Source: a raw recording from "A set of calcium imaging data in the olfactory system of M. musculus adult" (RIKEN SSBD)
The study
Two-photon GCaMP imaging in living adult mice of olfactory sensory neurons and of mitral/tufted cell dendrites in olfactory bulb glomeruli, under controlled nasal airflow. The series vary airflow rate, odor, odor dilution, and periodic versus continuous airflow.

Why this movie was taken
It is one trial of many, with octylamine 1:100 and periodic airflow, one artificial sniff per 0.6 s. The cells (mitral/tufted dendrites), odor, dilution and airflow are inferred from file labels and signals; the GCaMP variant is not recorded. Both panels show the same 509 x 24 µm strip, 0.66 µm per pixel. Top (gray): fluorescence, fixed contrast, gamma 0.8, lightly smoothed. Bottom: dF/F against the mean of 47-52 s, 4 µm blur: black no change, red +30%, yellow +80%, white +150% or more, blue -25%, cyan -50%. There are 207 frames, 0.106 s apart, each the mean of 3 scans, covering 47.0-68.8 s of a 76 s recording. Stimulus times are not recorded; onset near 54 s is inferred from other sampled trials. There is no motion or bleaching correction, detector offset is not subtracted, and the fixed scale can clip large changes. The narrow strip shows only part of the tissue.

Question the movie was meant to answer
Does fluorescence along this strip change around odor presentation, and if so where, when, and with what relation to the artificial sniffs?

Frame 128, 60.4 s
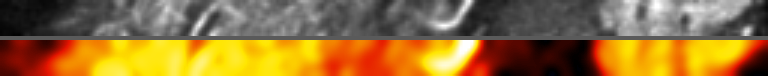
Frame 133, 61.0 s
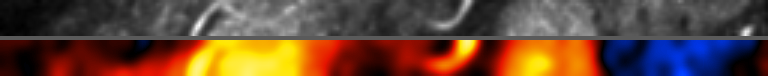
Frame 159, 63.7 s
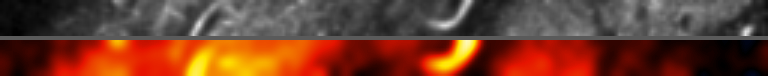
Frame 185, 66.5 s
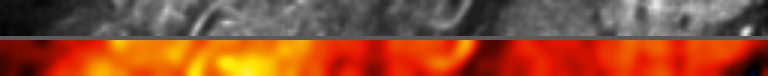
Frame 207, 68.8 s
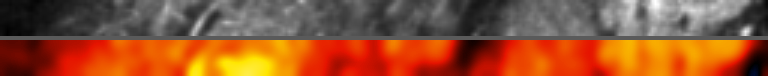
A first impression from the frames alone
The dim-end glomerulus stops cycling after odor, then cycles again about 0.25 s later in the sniff, nearly opposite its earlier phase. Seen: it peaks with the glomerulus beside the bright structure before and during odor. From 61.3 to 63.0 s it climbs to about 40% with almost no cycling. From 64.3 s it peaks in the other glomerulus's troughs for at least seven cycles. Established: tufted and mitral cells tend to prefer different sniff phases, and weaker input delays responses. Inference: the rhythm disappears before returning at a new phase. That suggests one dendritic population or input replaces another, with the two briefly cancelling, more than a smooth delay. If so, odor history can change the sniff phase a glomerulus reports to plain air.

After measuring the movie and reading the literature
Glomerulus flips sniff timing after odor ends
In one trial, after a smell ended, one of six patches of smell-processing dendrites went quiet for about two sniffs, then pulsed at almost the opposite moment of each of the last ten sniffs, while the other five kept their old timing.

This is one trial, with no other movies, no recorded airflow, no reference fluorophore and no cell identity. Cause and repeatability are therefore untested.

What is seen: of six glomerulus-like regions, one changes its sniff phase after odor. The dim-end region moves by 154 deg; the other five move by 2-10 deg. Its pulses opposed the glomerulus beside the bright structure in 0 of 12 cycles before odor, 0 of 8 during, and 10 of 10 after 62.8 s. The other regions opposed it in 0 of 40 late region-cycles. The peak lag went from 0.015 s to 0.26-0.27 s of a 0.6 s cycle. The new phase is already present near 62.7 s and grows fourfold, earlier than the first reader's 64.3 s.

Could processing make it? Averaging three scans gives 0.106 s frames, about 5.6 per cycle: enough for the phase, too coarse for fine waveform. Averaging, excerpting and display act equally on neighbours, which keep their phase. A single narrow plane could hide local depth movement, but in-plane shifts are at most 0.042 display px in this window and late sharpness is not sniff-locked there. The strip cannot show the rest of the glomerulus.

What causes it is inference. The silence needs no cancellation: other regions also lose much of their rhythm at 61-62 s, and one new-phase rhythm growing from zero fits as well as two competing ones. The late rhythm is carried most by pixels with the largest tonic rise (r 0.92 raw, 0.77 per baseline brightness). I favour sniff-locked suppression of raised activity, at about 45%. Published imaging shows clean-air suppression visible only at high activity (PMC6597857).

Measurements and print against this: a neighbour equally raised does not invert. The waveform is not decisive, and proportional scaling fits worse. The late map resembles the pre-odor map poorly (r 0.28 per baseline), so different dendrites, as the first reader proposed, remain plausible at about 30%. The hook-shaped process shares the late phase and loses it as it dims, but was already opposed in 4 of 12 pre-odor cycles, so it is weaker support than it first looked. PMC8059884 finds little evidence for suppression by lateral inhibition, which favours altered input. Drift hidden in the silence is not excluded, and a delay cannot be told from an advance.

Opposite-phase cells and prolonged post-odor activity are known. What I did not find in papers I could read is one glomerulus changing sides after odor while its neighbours hold. The likely source paper and the odor-afterimage paper were closed to me. Repeats with sensory-axon imaging, and clean-air sniffs after a tonic rise produced without odor, would separate the causes.

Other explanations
1. One dendritic population replaces another (first reader): about 30%. For: two fixed phases; the late map differs from the pre-odor map, r 0.28; mitral and tufted calcium differ in sniff phase (PMC7378796). Against: no mixed-phase pixels, no second-harmonic excess (0.06±0.04), no need for cancellation. It is compatible with explanation 1 if the tonic dendrites are a subset. Cell type unknown.
2. Changed sensory input (residual octylamine between sniffs, or a slower drive): about 15%. Against: other odor-excited regions keep phase. Needs axon imaging; not excluded.
3. Smooth delay: constant-amplitude drift is rejected (BIC -314 against -366), drift hidden in the silence is not (-364). A 0.26 s delay cannot be told from a 0.34 s advance.
4. Motion, depth or scatter: about 5%. In-plane sniff-locked shift in the dim-end window is at most 0.042 display px (0.042±0.013 late; a 1 px control was recovered). Texture sharpness, a rough focus proxy, is not sniff-locked in the dim end late (0.005±0.006) though it was before odor (0.044±0.008) and is in G5. The dark gap keeps the old phase, so scatter opposes the flip. No reference channel, so local depth motion is not ruled out.
5. Display, saturation, splicing or aliasing: under 2%; at most 0.4% saturated pixels, stable neighbours in the same frames.

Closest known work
Nearest opened: PMC6597857 (passages): phasic suppression of mitral and superficial tufted cells by odor or clean-air inhalation, visible at high ongoing activity. Left as new: one region changing from inhalation-peaked to nearly opposite after one odor pulse, for 10 of 10 cycles, while five of five other regions hold.
PMC7378796 (opened): mitral and tufted cells lock to different sniff phases; a static cell-type difference, mitral calcium locking weak and dispersed.
PMC8059884 (opened, passages): prolonged glomerular glutamate after odor; suppressed calcium nearly always goes with suppressed glutamate, 'little evidence' for lateral inhibition. This goes against my preferred cause and favours an input origin. No inversion in the passages.
PMC6397952 (opened, passages): OFF-like concentration-decrement responses; spike counts, not preferred phase.
PMC4672005 (opened, passages): timing during odor against concentration and adaptation.
PMC3610170 (opened, passages): post-odor responses explained by sniff bursts; airflow is regular here.
PMC3761593 (Patterson 2013, odor afterimage; tried, not open): may hold a similar case; unread.

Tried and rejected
- Mixed-phase pixels or second harmonic as signs of two coexisting components: none.
- Dip against late-peak by waveform: near-symmetric, not decisive.
- Raised level as a sufficient cause: rejected by G2.
- Hook as a clean second flip from baseline: withdrawn, 4 of 12 pre-odor cycles were already opposite.
- First registration attempt failed, rerun in a check.
- Bottom-panel colour decoding not reliable enough for values.
- Ten literature searches: no report of this inversion in titles or opened passages.
- Not possible: other trials, sensory axons, identified cells, recorded airflow, reference channel.

